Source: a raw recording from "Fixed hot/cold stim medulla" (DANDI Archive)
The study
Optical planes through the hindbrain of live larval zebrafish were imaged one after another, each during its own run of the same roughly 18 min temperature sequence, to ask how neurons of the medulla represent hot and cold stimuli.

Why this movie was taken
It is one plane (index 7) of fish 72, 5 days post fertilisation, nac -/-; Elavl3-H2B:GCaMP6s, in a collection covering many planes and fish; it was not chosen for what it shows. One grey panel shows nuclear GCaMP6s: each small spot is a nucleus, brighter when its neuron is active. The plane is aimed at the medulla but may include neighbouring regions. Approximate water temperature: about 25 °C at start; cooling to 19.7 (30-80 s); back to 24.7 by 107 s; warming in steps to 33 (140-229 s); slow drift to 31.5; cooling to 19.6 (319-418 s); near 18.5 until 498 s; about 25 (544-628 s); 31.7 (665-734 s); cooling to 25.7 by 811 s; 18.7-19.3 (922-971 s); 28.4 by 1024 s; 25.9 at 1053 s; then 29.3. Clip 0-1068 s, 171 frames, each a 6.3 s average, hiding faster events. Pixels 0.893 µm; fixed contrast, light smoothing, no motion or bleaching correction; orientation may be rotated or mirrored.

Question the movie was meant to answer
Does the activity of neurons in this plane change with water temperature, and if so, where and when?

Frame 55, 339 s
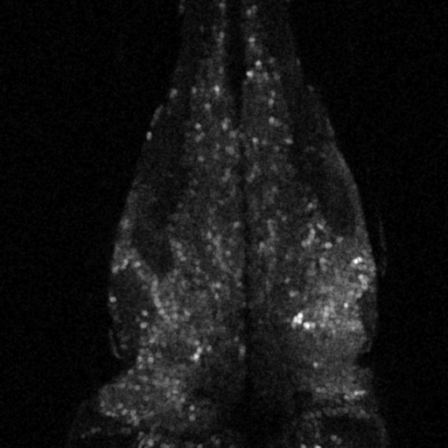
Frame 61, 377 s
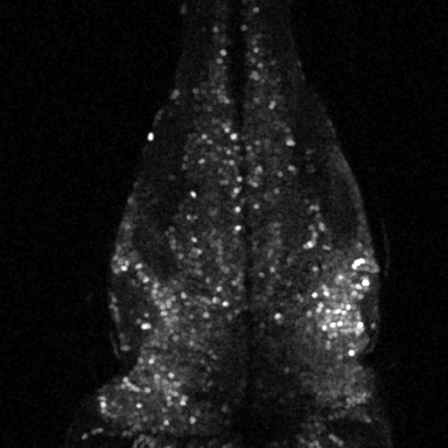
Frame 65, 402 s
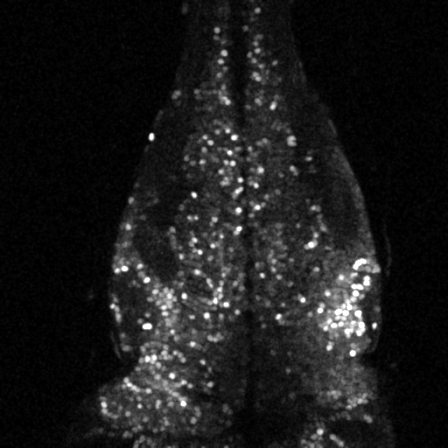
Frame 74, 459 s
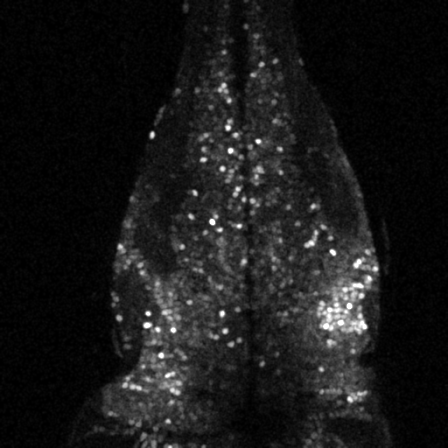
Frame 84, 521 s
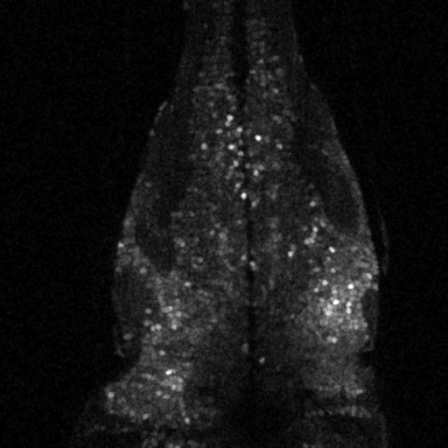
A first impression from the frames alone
Compact bilateral warm cells switch on late in strong heat and off in the upper twenties. Seen: the main group is present at 220-352 s and 697-780 s, with few nuclei and nearly fixed positions, and both sides shut off in both coolings. Interpolating the listed water temperatures puts the shut-off at roughly 26-28 °C in both ramps, although it first becomes clear only above about 31 °C. It is not identifiable in the later 28-29 °C warming. Inference: a high on-threshold or slow integration, with persistence once on. The delayed second onset could partly be depth drift.

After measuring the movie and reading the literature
Bilateral hindbrain cells follow strong heat late
In one larval fish, a few nerve cells on both sides of the hindbrain stayed quiet as the water warmed through 30 °C, brightened only in strong heat after a lag of roughly 20-70 seconds, and went dark with a similar lag on cooling, although cold-responsive cells in the same view followed the water much faster.

First, what the data cannot settle. Heat duration was not varied independently, there was no focus correction, and the right-hand group in the main movie had no warming frame at matching depth (0 of 3 nuclei). So the delayed switching is seen; integration, its cause and its use to the fish are not tested.

The cells themselves are real. A map of pixels bright only late in strong heat, made without choosing a place, has its five strongest peaks on the described bilateral group. Nuclei chosen from the first heat bout alone repeat in the second: 5 of 6 in the main movie and 7 of 7 in plane 6 are more than twice as bright in cooling as in warming, with none reversed. The right group is still dark at 684 s in 31.7 °C water, and still bright at 779 s in 28.2 °C water.

Focus is the main worry. Tissue slides with warming rate, and the right group's second onset falls beside a positional jump. Averaging 15 raw frames cannot create a lag of tens of seconds, but a single uncorrected plane can hide nuclei during warming. Against this, 11 of 11 nuclei that could be compared at matching depth stay brighter in cooling, and plane 6, a separate run of the same fish, shows the same onset near 704 s. Those matched warming frames were somewhat cooler, and selection partly overlapped them.

Water lag or indicator decay is unlikely: 147 cold-responsive nuclei in the same plane fall by half a median 15 s after warming starts.

The first reader suggested a high on-threshold or slow integration, with persistence. One threshold near 29-29.5 °C on slowly filtered temperature (20-70 s) fits better than static tuning in 10 of 10 nuclei and better than a two-threshold latch in 10 of 10, but the margin over the latch is only 0.01-0.17 in R². Off temperature was lower in the faster cooling in 10 of 10, again favouring a lag over a fixed off-temperature, though some differences are within one frame.

The compact bilateral group is shown in one of three fish and in two neighbouring planes. Fish 95 has 11 of 21 dispersed late nuclei and fish 92 has 1 of 6, at unmatched depths. The nearest paper opened, PMC12151342, concerns zebrafish temperature and movement coding and does not, in the part read, describe this group. Slow heat-responsive hindbrain cells are recalled from memory as known; that could not be checked. The decisive test is 31-33 °C steps of 10, 30 and 90 s with volumetric imaging.

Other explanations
1. Focus drift, about 10-15% as main cause; it certainly distorts onset. For: tissue moves up to 6.8 px with warming rate; the right group's second onset coincides with a position jump (3.8 to about 1 px) near 684 s; local match to the 'on' plane falls at 672-684 s (right 0.68 and 0.62); right trio has 0 of 3 depth-matched tests. Against: 11 of 11 testable nuclei keep the contrast at matched depth; plane 6 has the same onset, about 704 s, with smoother drift; the right group is bright at 226-232 s while its surroundings resemble the silent plateau (0.85-0.86). Patch match is affected by activity, so it is an imperfect depth measure, and drift recurs with the stimulus in every run.
2. Water or tissue thermal lag, or indicator decay, under 5%: 147 cold nuclei in the main movie fall by half a median 15 s after warming begins (90th percentile 22 s); 55 or more of 71 fitted cold nuclei have zero or negative delay.
3. Latch with two thresholds, about 30%: R² 0.52-0.91, close to low-pass. Not excluded.
4. Struggle-triggered, about 5-10%: events near 214 and 684 s fit, but events at 100 and 534 s give no sustained response and plane 6 has no flagged brightness event near 700 s. Swimming was not recorded here.
5. Selection: split-half 12 of 13 nuclei in the two planes, reverse 0.

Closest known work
Nearest opened: PMC12151342 (Anderson et al. 2025; first part read). Same: larval zebrafish temperature processing, mixed-selectivity temperature and motor neurons. Different: the part read describes no bilateral rostral hindbrain group with a lag of tens of seconds and a threshold near 30 °C. A word search of it returned no match even for common words, so it is not evidence of absence.
Abstract openings only, not opened: PMC10624821 (Drosophila, fast thermosensory ON transients); PMC8139836 (C. elegans, thermosensory/motor activity outlasting the stimulus through feedback).
From memory, untested: fast and slow heat-ON hindbrain types in larval zebrafish (Haesemeyer et al. 2018); tried ids not in the collection. If right, slow heat cells are a known kind, and what is left as new is the compact bilateral location, the lag of tens of seconds and the threshold near 30 °C.

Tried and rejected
- Static temperature tuning: worse in 10 of 10 nuclei.
- Depth matching of the right main trio: failed, no usable warming frame.
- Indicator decay and thermal lag: rejected by cold nuclei.
- Latch against low-pass: run; low-pass ahead in 10 of 10 but narrowly, so not decisive.
- Compact group in other fish: not found, though fish 95 has 11 of 21 dispersed late nuclei.
- Could not be run: a duration-controlled heat step, true focus correction, swim record, atlas registration.
- First registration script failed on a library option and was rerun.

